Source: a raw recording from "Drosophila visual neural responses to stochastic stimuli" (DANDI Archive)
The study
The authors alter ion channel expression in single cell types of the fly motion-detection circuit and image neurons in the optic lobe of living flies viewing visual stimuli. T4 cells (light edges) receive excitation from Mi1 and Tm3 and inhibition from Mi4 and CT1.

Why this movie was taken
It is one of many recordings, collected to ask how input timing sets the speed tuning of motion detection; it was not chosen for what it shows. A living female Drosophila melanogaster with RNAi against the potassium channel slowpoke in Tm3. Two-photon imaging (930 nm) of Tm3 axons with GCaMP6f, brighter when calcium rises. One fluorescence panel. The clip is raw frames 5793-6572 of 11577, four averaged per frame: 195 frames, 0 to 59.69 s, using the stated 13 Hz (a header saying 3 Hz is taken as an error). What was shown during the clip is not stored. Horizontal stripes or uniform background flicker are probably stray stimulus light. Frames appear already motion-corrected, which can leave black margins and jumps; 1 px smoothing, fixed contrast, gamma 0.9, enlarged 2x. No bleaching correction. Scale not recorded; the picture may be rotated or mirrored.

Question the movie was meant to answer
How does calcium in Tm3 axons vary over time during visual stimulation when slowpoke is targeted, for comparison with control flies?

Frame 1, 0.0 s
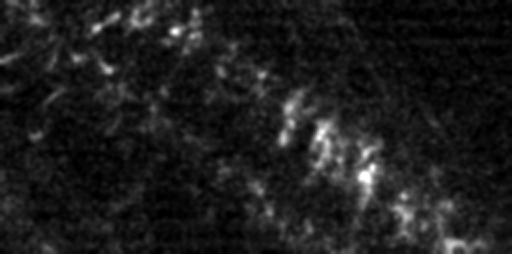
Tm3 neurons carry the light-increment (ON) signal across the medulla: their dendrites are driven by L1 and other inputs, and their axons release acetylcholine onto T4 dendrites in medulla layer 10. Each Tm3 gathers input from several columns, and its layer-10 processes do not map onto single columns (PMC5435463). T4 compares this excitation, along with that from Mi1, with inhibition from Mi4 and CT1 arriving from neighbouring points, so the time course of Tm3 output helps set which speeds T4 prefers. Slowpoke is a potassium channel opened by calcium and depolarisation together. It normally helps end calcium entry, so knocking it down could enlarge or prolong terminal calcium signals, although compensation by other channels is possible.

Here the Tm3 arbors form an oblique row of knotted clusters, neighbours along the retinotopic map rather than one per column. Faint thin fibres run through the dark space beyond the row, as Tm axons do on leaving the medulla for the lobula (PMC6797552), so the row is probably the innermost medulla output layers. In the close-up, one arbor has two swollen, bouton-like varicosities above a tapering neurite. A fainter patchy band runs below, probably a shallower layer of the same axons. The lower arbors of the row are brightest, but one frame cannot separate higher calcium from more indicator or better focus. Whether any terminal is responding, or merely at rest, must come from changes over time.

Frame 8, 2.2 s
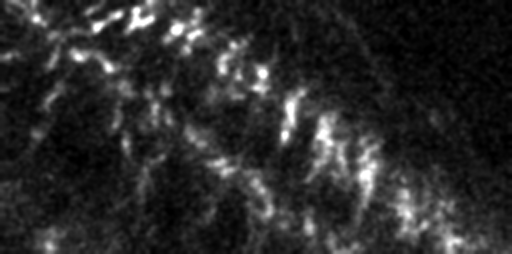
The Tm3 axons went through a fall and rise in calcium, so they were probably responding to changing light rather than resting. The strongly lit arbors at the start lost most of their GCaMP6f signal within about 0.6 s and stayed low until about 1.5 s. Signal then returned, first modestly in the middle and upper arbors of the row (1.8 s), then across the field by 2.2 s. The sharply focused but dim arbors at 1.5 s make focus drift an unlikely sole cause, though it does blur some moments between.

The likely sequence is that depolarisation opens voltage-gated calcium channels in the terminals, then calcium is pumped out and buffered as drive falls. Rising together across many columns suggests a broad brightening; the slight lead of some arbors could reflect a moving edge, but this sampling is too coarse to tell. The second band below also rises, so it holds active Tm3 processes. Without controls, the slowpoke effect cannot be judged.

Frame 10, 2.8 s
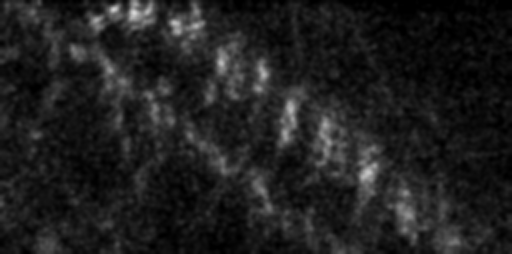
The Tm3 terminals are ending their second calcium rise, and they do so together. Most arbors along the row had already lost much of their GCaMP6f signal by 2.5 s, and by 2.8 s the branches that stood out at the peak were faint, leaving mainly the thicker varicosities. The lower band of Tm3 processes dimmed over the same interval, so the whole arbor seems to follow a shared drive. The picture is softer at 2.8 s, so a slight focus change probably exaggerates the loss of fine branches, but dimming had begun before that.

The likely cause is that excitation fades, calcium channels close, and pumps and buffers clear the calcium, which would lower acetylcholine release onto T4. Visible decline within about 0.3 s means that slowpoke knockdown has not locked terminals into sustained high calcium. A subtler prolongation could still be present, since the four-frame averaging and GCaMP6f's own decay blur the timing.

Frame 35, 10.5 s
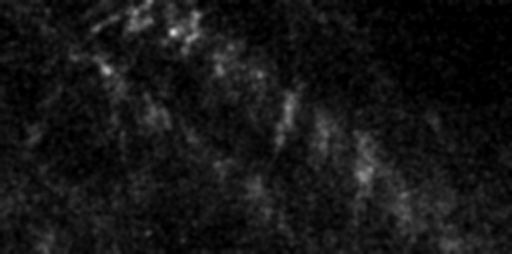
The Tm3 terminals held high calcium for about two seconds, then sank to a low state, probably because the light stopped changing. From 3.1 to 5.2 s both bands stayed strongly lit. The upper arbors and their stretch of the second band peaked first, around 3.4-3.7 s, and the lower arbors of both bands peaked at 4.6-4.9 s. GCaMP6f then roughly halved between 5.2 and 5.8 s, and by 6.8 s most of it had gone, though the varicosities stayed crisp, so calcium really fell; defocus or bleaching would not explain it. A brief partial rise at 7.4 s, mostly in the mid and lower main row, and a weaker one in the upper arbors at 8.0 s did not restore the high state.

The stray stimulus light was irregular up to about 5 s and then became regularly striped, so the display probably went from changing to steady. Constant light would leave ON neurons with little drive, letting pumps clear calcium and reducing release onto T4. The second band faded beside the main-row arbors it adjoins, upper stretch first, as expected if both belong to the same axons. Such clearance shows that slowpoke-targeted terminals can remove large calcium loads, but not whether they do so at normal speed.

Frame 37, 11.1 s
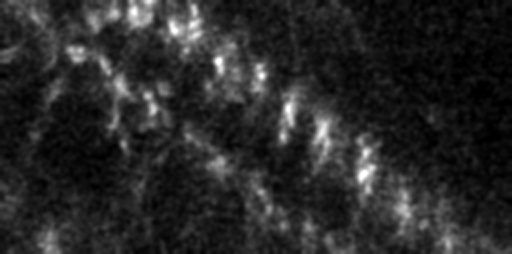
The Tm3 terminals are starting a new calcium rise, ending the quiet spell seen since about 6.8 s, and the upper arbors lead by one sample. At 10.8 s the arbors were sharp enough to resolve paired thin branches, and the upper clusters had already gained GCaMP6f while the lower ones were still at their floor. By 11.1 s varicosities along the whole main row and the second band shone strongly. The picture is softer at 11.1 s than at 10.8 s, so the step is calcium entering rather than refocusing, though a small depth shift may change which branches show.

The stray stimulus light had lost its regular stripes from about 10 s, so the display was probably changing again. Renewed ON drive would open voltage-gated calcium channels and raise acetylcholine release onto T4. The short lead of the upper arbors could mean that their part of the visual field brightened first, although one sample is thin evidence. The strong response shows that the quiet terminals had stayed excitable. Slowpoke loss should matter most for the peak and decay, which are not yet visible.

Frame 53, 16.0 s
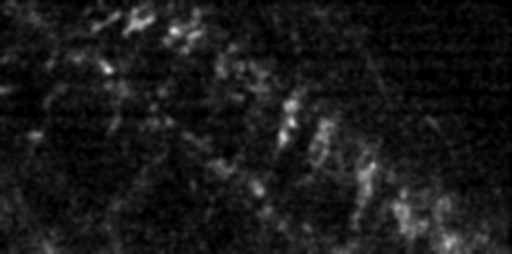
The Tm3 terminals kept responding for almost five seconds, with three more rises about as large as the one at 11.1 s. Within 0.9 s of that peak GCaMP6f had dimmed strongly in the upper arbors and the adjoining second band, while mid-row arbors and the lower second band stayed brighter. Calcium then climbed back across both bands at 12.9 and 13.8 s, and again at 15.4 s, when the mid and lower arbors rose most. Between these peaks the signal fell only part of the way to its floor. By 16.0 s it had dropped by over 40% and the second band was reduced to scattered spots, although the varicosities were crisp, so simple blur is not the cause.

Probably repeated bouts of ON drive reopened calcium channels before pumps had finished, keeping release onto T4 raised. The stray stimulus light was irregular until about 15 s, as expected from a changing display, and the final fall followed its return to regular stripes. Uneven loss follows position along the row in both bands, which fits unequal visual drive better than a difference between bands. Declines between bouts show that calcium is not held high by slowpoke knockdown, but controls are needed to judge their speed.

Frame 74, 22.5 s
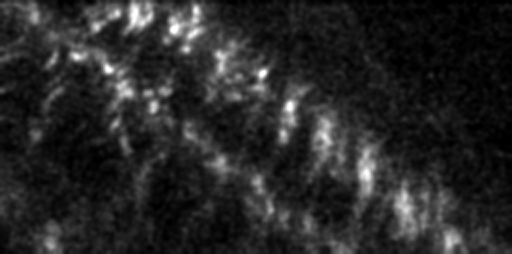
The Tm3 terminals sank into a second low-calcium state, then produced a strong shared rise by 22.5 s. GCaMP6f was faint along both bands from about 17 to 19 s, although blur exaggerates this at times. The mid and lower arbors were briefly brighter and crisper at 19.1 s while the upper ones stayed dim, and the upper arbors gained modestly at 20.6 s. The main rise came in two steps: at 22.2 s the branches were crisp and both bands already brighter, and at 22.5 s they were brighter still although the picture had softened, so calcium really rose.

The low state began about ten seconds after the previous one and again came with regular stripes in the stray stimulus light, from about 15 to 20 s. A display alternating between about five seconds of change and five of steady light would explain this rhythm. Probably renewed ON drive then depolarised the terminals and opened calcium channels, raising acetylcholine release onto T4. The two-second wait after the stripes ended suggests that the first strong brightening came late in a varying pattern. The terminals still swing between low and high calcium after slowpoke knockdown; whether these swings are larger or slower than normal needs controls.

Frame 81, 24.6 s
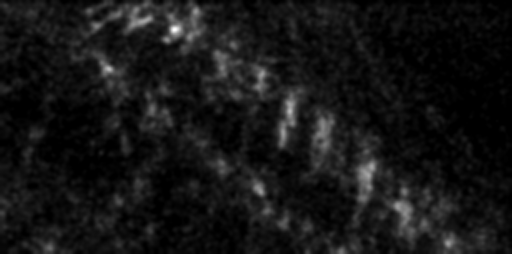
The Tm3 terminals left their calcium peak within about 0.6 s, then rebounded and held an intermediate level for about a second before sinking at 24.6 s. At 22.8 s the mid and lower arbors of the main row had already dimmed, while the upper arbors and the upper second-band processes beside them were still bright and sharp. By 23.1 s both bands were much fainter. GCaMP6f then recovered in both at 23.4-23.7 s, most clearly in the upper arbors, and the main row held much of this gain to 24.3 s while the second band slipped back. At 24.6 s the paired varicosities were still crisp, so falling calcium, rather than blur, explains the loss; signal was still above the earlier floor.

Probably a second bout of excitation reopened calcium channels before pumps and buffers had finished clearing the first load, keeping release onto T4 partly raised. Main row and second band rebound together, as expected for output sites of the same axons, so the slightly earlier loss in the second band may be no more than depth. The fast initial fall again shows that slowpoke-targeted terminals can clear calcium, but not whether they do so at normal speed.

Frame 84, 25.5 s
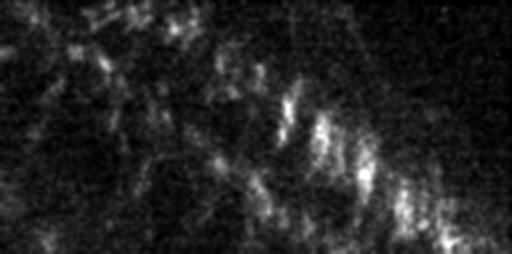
The Tm3 terminals have started another calcium rise, but this time it is uneven along the row. Calcium stayed low through 25.2 s, when the varicosities and tapering neurites were crisp but still dim. By 25.5 s the middle and lower arbors of the main row were strongly lit, including the swollen varicosity and its neighbours in the close-up. The upper arbors changed little, and the second band gained modestly, mainly in its lower stretch. Because the arbors were already in focus beforehand, calcium entry explains most of the step, although a small depth shift may have revealed a few extra branches.

Probably renewed ON drive reached some columns first or more strongly, opening calcium channels there and raising acetylcholine release onto their T4 partners. A local or moving light increase would do this, but so could unequal indicator, tissue tilt or catching a shared rise early. At 2.2 s the middle and upper arbors led instead, so a fixed lead of one end is unlikely. The slowpoke effect remains unresolved without controls.

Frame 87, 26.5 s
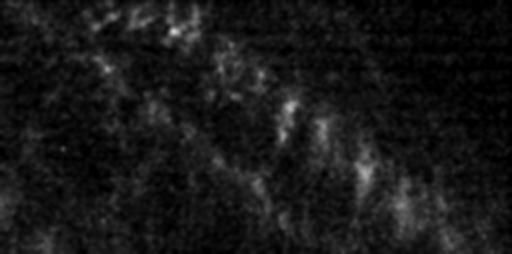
The Tm3 terminals completed a calcium rise that stayed in the middle and lower part of the row, and were clearing it by 26.5 s. At 25.8 s the lower arbors had begun to dim, from the looped arbor to the end of the row. The upper arbors changed by less than a fifth, no more than sharper focus would give, and the upper stretch of the second band did not gain at all. By 26.5 s the swollen varicosity was a weak wedge and the whole row was back near one low level.

The uneven start was therefore not a delay of a shared rise: the upper columns were simply not recruited. A light increase limited to the lower arbors' part of the visual field would do this. The same arbors rose most at 15.4 s, and both events came just as the stray stimulus light turned to regular stripes, so the switch to a steady display may itself brighten that part of the field. Waning excitation and calcium extrusion probably explain the decline, which had already begun by 26.2 s while branches were still resolvable. Loss of most of the signal within about a second again argues against sustained calcium after slowpoke knockdown.

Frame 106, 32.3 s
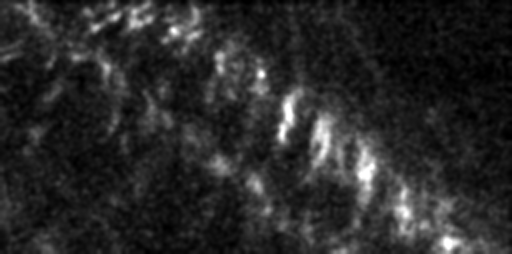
The Tm3 terminals stayed in a low-calcium state until about 30.2 s, broken by a small shared rise at 27.7 s, then produced two stronger rises with different patterns. At 30.5 s both bands were strongly lit, the second band especially, with beaded processes and looped fine branches in the main row, while the lowest arbors barely changed. By 31.4 s the same branches were still resolvable but dim, so calcium really fell. Signal then climbed in steps through 31.7 s, and at 32.3 s the middle and lower main-row arbors shone brighter than at 30.5 s, the lowest ones more than twice as bright. The lower stretches of the second band recovered nearly all their signal, its upper stretches only part, although the tissue looks slightly softer.

The quiet spell matches another stretch of steady stray light, and the first rise came within half a second of its end, so the display had probably begun to change. Two bouts of ON drive then opened calcium channels, with partial clearance between them, and reached different parts of the row most strongly. Recovering within about a second shows that these terminals can be driven again soon after a response. Whether slowpoke knockdown alters that still needs controls.

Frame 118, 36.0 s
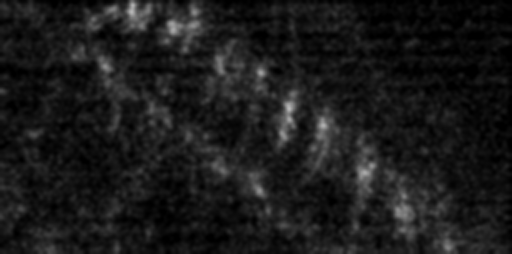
The Tm3 terminals held high calcium for about two and a half seconds, reaching the strongest level seen so far, then cleared most of it by 36.0 s. At 32.9 s the upper arbors and second band joined the already bright mid-row and lower arbors. GCaMP6f dipped in the upper and middle arbors and the second band at 33.5 s, while branches were still crisp, but the lowest arbors did not dip. At 34.2 s beaded second-band varicosities and looped main-row branches were all bright, about four times the lowest level of the row.

The dip suggests closely spaced bouts of ON drive in part of the row, each arriving before calcium had cleared and so adding to what remained. The lowest arbors may instead have been driven almost without a break. By 35.4 s both bands had lost roughly half their peak signal, and by 36.0 s most of the rest, with a thin tapering neurite still resolvable, so calcium fell; softer focus at 34.8 s probably exaggerates the first step. The stray stimulus light turned regular again at about 35 s, so the end of changing light probably let extrusion and buffering win. Clearance still works after this heavy load, but a modest slowing by slowpoke knockdown cannot be excluded.

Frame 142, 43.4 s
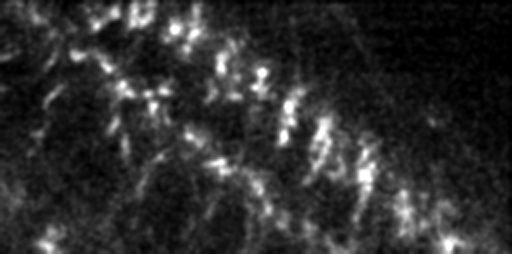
The Tm3 terminals spent about six seconds at mostly low calcium, with brief partial rises, then went through a staggered build-up to a strong field-wide rise at 43.4 s. Small shared rises at 37.5 and 40.3-40.6 s interrupted the quiet, the second roughly doubling the floor. At 40.9 s the paired varicosities and the looped neighbour were crisp but dim again, so the low state was real. The upper main-row arbors gained at 42.2 s while the lower ones stayed dim; the lower arbors then rose to about twice their usual level by 42.8 s as the upper ones slipped back. After a partial fall at 43.1 s, both bands lit up together, along with thin neurites beyond the second band.

The quiet spell again matches regularly striped stray light, and the build-up began after the light became irregular at about 40 s. Changing ON drive probably reached different parts of the row in turn before a broad brightening opened calcium channels everywhere, raising acetylcholine release onto T4. The thin neurites are probably axon shafts, so calcium also rises between the bouton clusters. The size of this rise argues against substantial bleaching or lasting fatigue, but does not isolate a slowpoke effect.

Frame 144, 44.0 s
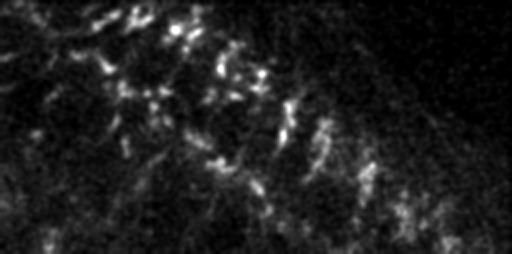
The Tm3 terminals are already clearing this large calcium rise, and the lower end of the main row is clearing it first. By 44.0 s the arbors from the looped one downward had lost about 35-50% of their GCaMP6f signal, whereas the paired varicosities and most upper arbors had lost only about a quarter to a third. The tissue was blurred at 43.7 s but crisp again at 44.0 s with the lower arbors still dim, so calcium probably fell there. The loss of the small looped branch could instead be a depth shift.

Excitation is probably waning, so extrusion and buffering overtake calcium entry. Lower arbors did not always fade first: at 12.0 and 33.5 s the upper ones did. The order therefore probably follows which part of the visual field lost its drive, though tissue tilt could also produce it. The second band and its thin neurites faded moderately. Even after this strong load, decline begins within about 0.3 s, so slowpoke knockdown does not hold all terminals at peak calcium.

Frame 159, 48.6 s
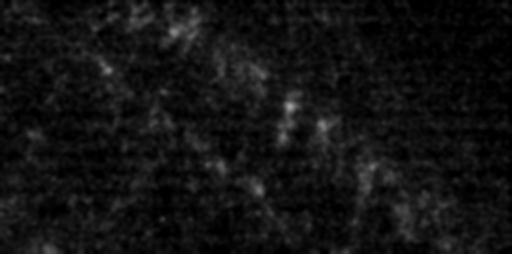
The Tm3 terminals produced one more calcium rise before settling into a low state, and this rise was uneven. GCaMP6f had fallen by 44.6 s, with branches crisp, then began to climb. At 45.5 s the swollen varicosity, the looped arbor and the lowest arbors shone brighter than at 44.0 s, and so did the uppermost clusters. Yet the cluster above the paired varicosities and the middle of the second band stayed weaker in this sharp frame, so renewed ON drive probably reached some columns more strongly.

The lower arbors lost about half their signal by 46.2 s, while some uppermost clusters held on longer. By 46.5 s the whole row was near its low level; what followed was not a slow tail but a quiet state with a slight rise at 47.4 s and a further fall to the floor by 48.6 s, where blur exaggerates the loss. Extrusion probably dominates the fast phase. The stray stimulus light had turned to regular stripes at about 45 s, so this is again a rise of the lower arbors at the switch to steady light, followed by quiet, as at 25.5 s. Nothing here requires slow clearance after slowpoke knockdown, although a mild slowing would be hidden at this sampling.

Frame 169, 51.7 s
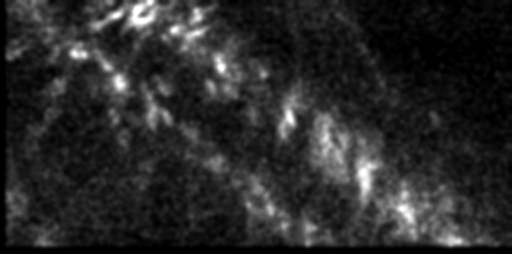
The Tm3 terminals stayed at low calcium until about 50.2 s, then began a rise that appeared first in the upper arbors and later down the row. At 50.8 s the upper main-row arbors and the upper second band were already strongly lit, while the looped arbor and its tapering neighbour were resolvable but still dim. The lowest arbors gained by 51.1 s, and by 51.7 s the mid and lower arbors were bright too.

Probably ON drive reached different columns at different times, opening calcium channels and raising acetylcholine release onto their T4 partners. The order is opposite to 25.5 s, when the lower arbors led, so fixed differences in indicator or excitability cannot easily explain both; a changing light pattern fits better. The tissue moved at 51.7 s, however, and the looped arbor became a broad meshwork, so a new depth probably inflates that last gain. The slowpoke effect remains unresolved.

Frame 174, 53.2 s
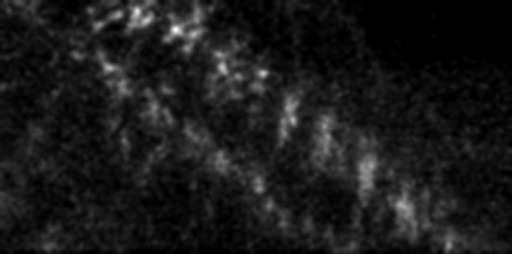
The Tm3 terminals held raised calcium for a little over a second, with a second boost on top, before GCaMP6f dropped across both bands by 53.2 s. The second band and some upper arbors had faded by 52.3 s while branches were crisp, yet the swollen varicosity and lower arbors stayed fairly bright. Both bands then brightened at 52.6 s, and at 52.9 s the bead-like varicosities of the upper and middle clusters stood out strongly, although sharper focus helps there. The lowest arbors were already dimming.

Probably a second bout of ON drive reopened calcium channels before the first load had cleared, much as around 33-34 s, briefly sustaining acetylcholine release onto T4. The final fall is softened by blur, so its speed is uncertain. The looped arbor's meshwork narrowed again, supporting a depth shift at 51.7 s, but the swollen varicosity's persistent brightness suggests that its gain was largely real. Slowpoke's contribution to this plateau cannot be separated from repeated drive.

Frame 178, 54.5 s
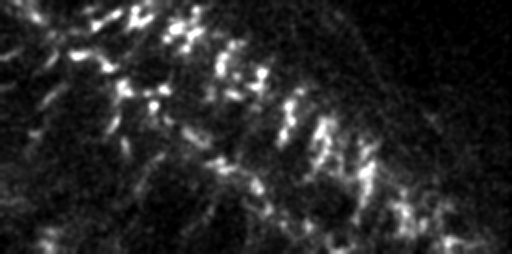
The Tm3 terminals cleared only part of their calcium before another strong rise lit both bands by 54.5 s. The preceding fall was real and not just blur, because at 53.5 s the paired varicosities and a tapering neurite were resolvable but dim, yet the row was still about half again above its floor. Recovery began at once: the upper clusters gained at 53.8 s and clearly by 54.2 s despite soft focus, while the lower arbors barely moved. Within the next 0.3 s, varicosities along the main row, the beaded second band and the thin neurites beyond it all brightened; the lowest arbors gained less.

Probably ON drive returned to the upper part of the row first and then became widespread, reopening calcium channels and raising acetylcholine release onto T4. Much sharper focus at 54.5 s inflates the last step, especially for thin neurites, but the varicosities far exceed their level at 53.5 s. Terminals so recently loaded can respond strongly again, so slowpoke knockdown leaves no obvious lasting refractoriness, though subtler changes need controls.

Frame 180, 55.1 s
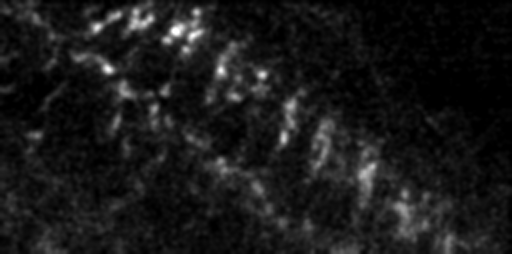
The Tm3 terminals are clearing this calcium rise within about 0.6 s of its peak, with the uppermost arbors lagging slightly. Blur at 54.8 s makes the first drop hard to read, but by 55.1 s the beaded and looped arbors were resolvable again and much dimmer than at 54.5 s, so calcium really fell. The second band and the thin neurites beyond it lost much of their GCaMP6f signal, while the uppermost main-row clusters kept a little more than the rest.

Probably ON drive has weakened, calcium channels are closing, and extrusion and buffering are lowering terminal calcium and hence acetylcholine release onto T4. The upper arbors also held on longer at 44.0 s, but they faded first at 12.0 and 33.5 s and were not the last to fade at 26.5 s. The order of decay therefore varies as the order of rises does, which fits changing visual drive along the row better than a fixed difference in clearance between arbors. Prompt decline again argues against calcium locked high by slowpoke knockdown, but not against modest slowing.

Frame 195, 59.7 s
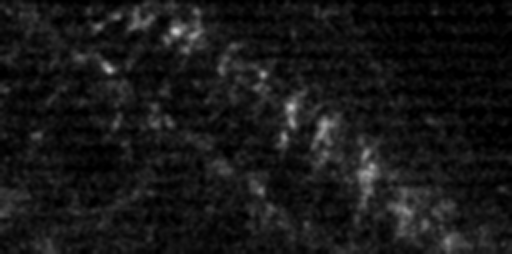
The Tm3 terminals fired one more calcium rise, led by the lower arbors, then returned to a low state that lasted to the end of the clip. By 55.4-55.7 s the swollen varicosity, looped arbor and lowest arbors had brightened strongly; they were already fading at 56.0 s, when the cluster above the paired varicosities was dim. At 56.6 s that cluster and the second band beside it gained GCaMP6f while the lower arbors fell. These opposite changes in fairly crisp tissue fit separate drive to different parts of the row, although tilt with a depth shift could mimic them.

The stray stimulus light again turned to regular stripes at about 55 s. Lower-arbor rises at this switch were also seen at 15.4, 25.5 and 45.5 s, so they may be a repeated response to the display going steady. Calcium then fell throughout, reaching the floor at about 58.8 s, with only a slight rise at 59.1 s. Probably extrusion and buffering restored the resting level, lowering release onto T4. One uppermost cluster stayed relatively bright even here, which favours more indicator, better focus or higher baseline calcium. Slowpoke-targeted terminals thus still respond and recover after a minute of activity; whether their kinetics are altered needs controls matched for stimulus.

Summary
Tm3 neurons carry light-increment signals to T4 dendrites. Depolarisation opens calcium channels in their axon terminals, which drives acetylcholine release, and extrusion and buffering then clear the calcium. Here the terminals alternated, about every ten seconds, between roughly five seconds of strong, fluctuating calcium and five of mostly low calcium. Active stretches ran at about 2-5, 11-16, 22-26, 31-36, 42-46 and 51-57 s, with quiet ones between. The stray stimulus light in the picture follows the same ten-second cycle, irregular before and during most of each active stretch and regularly striped during quiet, so the display probably alternated between changing and steady light and calcium followed within about a second or two. Inside an active stretch, calcium rose and fell several times, with peaks such as 2.2, 11.1, 12.9, 15.4, 22.5, 34.2, 43.4, 45.5, 51.7, 52.6 and 54.5 s; the highest, at 34.2 s, was about four times the floor. Small partial rises also broke the quiet (7.4, 27.7, 37.5, 40.6 s). Most rises spread across the field, but several were uneven along the row (15.4, 25.5, 42.2-42.8, 45.5, 50.8 and 55.7 s). Depth shifts and blur distort fine branches, but repeated falls in crisp frames show that calcium really changed. Bleaching was not evident.

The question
The movie answers this partly. Calcium in slowpoke-targeted Tm3 axons follows a slow on-off rhythm with faster fluctuations on top, rising within about 0.3-1 s and usually starting to fall within a second. Slowpoke knockdown leaves terminals excitable and able to clear calcium. Comparison clips do not reveal a slowpoke effect. One control fly had peaks of similar size relative to its floor (about 3.5 times) and a similar median time to fall by half (about 0.6 s). A second control was nearly silent until late and then rose far more. Two other slowpoke flies followed the same ten-second cycle with smoother, longer active stretches. Flies thus differ as much within a genotype as between them. The stimulus is not known to match between clips, knockdown is not verified here, and sampling at about 0.3 s plus GCaMP6f kinetics would hide modest changes in decay.

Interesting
First, rises led by the lower arbors recur just after the stray light turns steady (15.4, 25.5, 45.5 and 55.7 s, not at 35 s), while upper arbors lead soon after it starts changing (10.8, 20.6, 50.8 s). This could mean that the switch to a steady display brightens one part of the visual field. Confidence is moderate, because the pattern was noticed afterwards and covers six cycles. Aligning traces to the stimulus log and mapping receptive fields would test it.

Second, each stretch of the second band follows the main-row arbors beside it (correlations of about 0.9) rather than acting as a band of its own, as expected if both are output layers of the same axons. Apparent differences between bands are probably differences in visual position or focus. Confidence is moderate. Volumetric imaging of single Tm3 cells would test it.

Third, closely spaced rises at 32.3-34.2 s and 52.3-52.6 s begin before earlier calcium has cleared, which could temporarily boost release onto T4. Confidence is low, because drive itself may have grown. Paired flashes at varied intervals, imaging calcium and acetylcholine in control and knockdown flies, would test it.

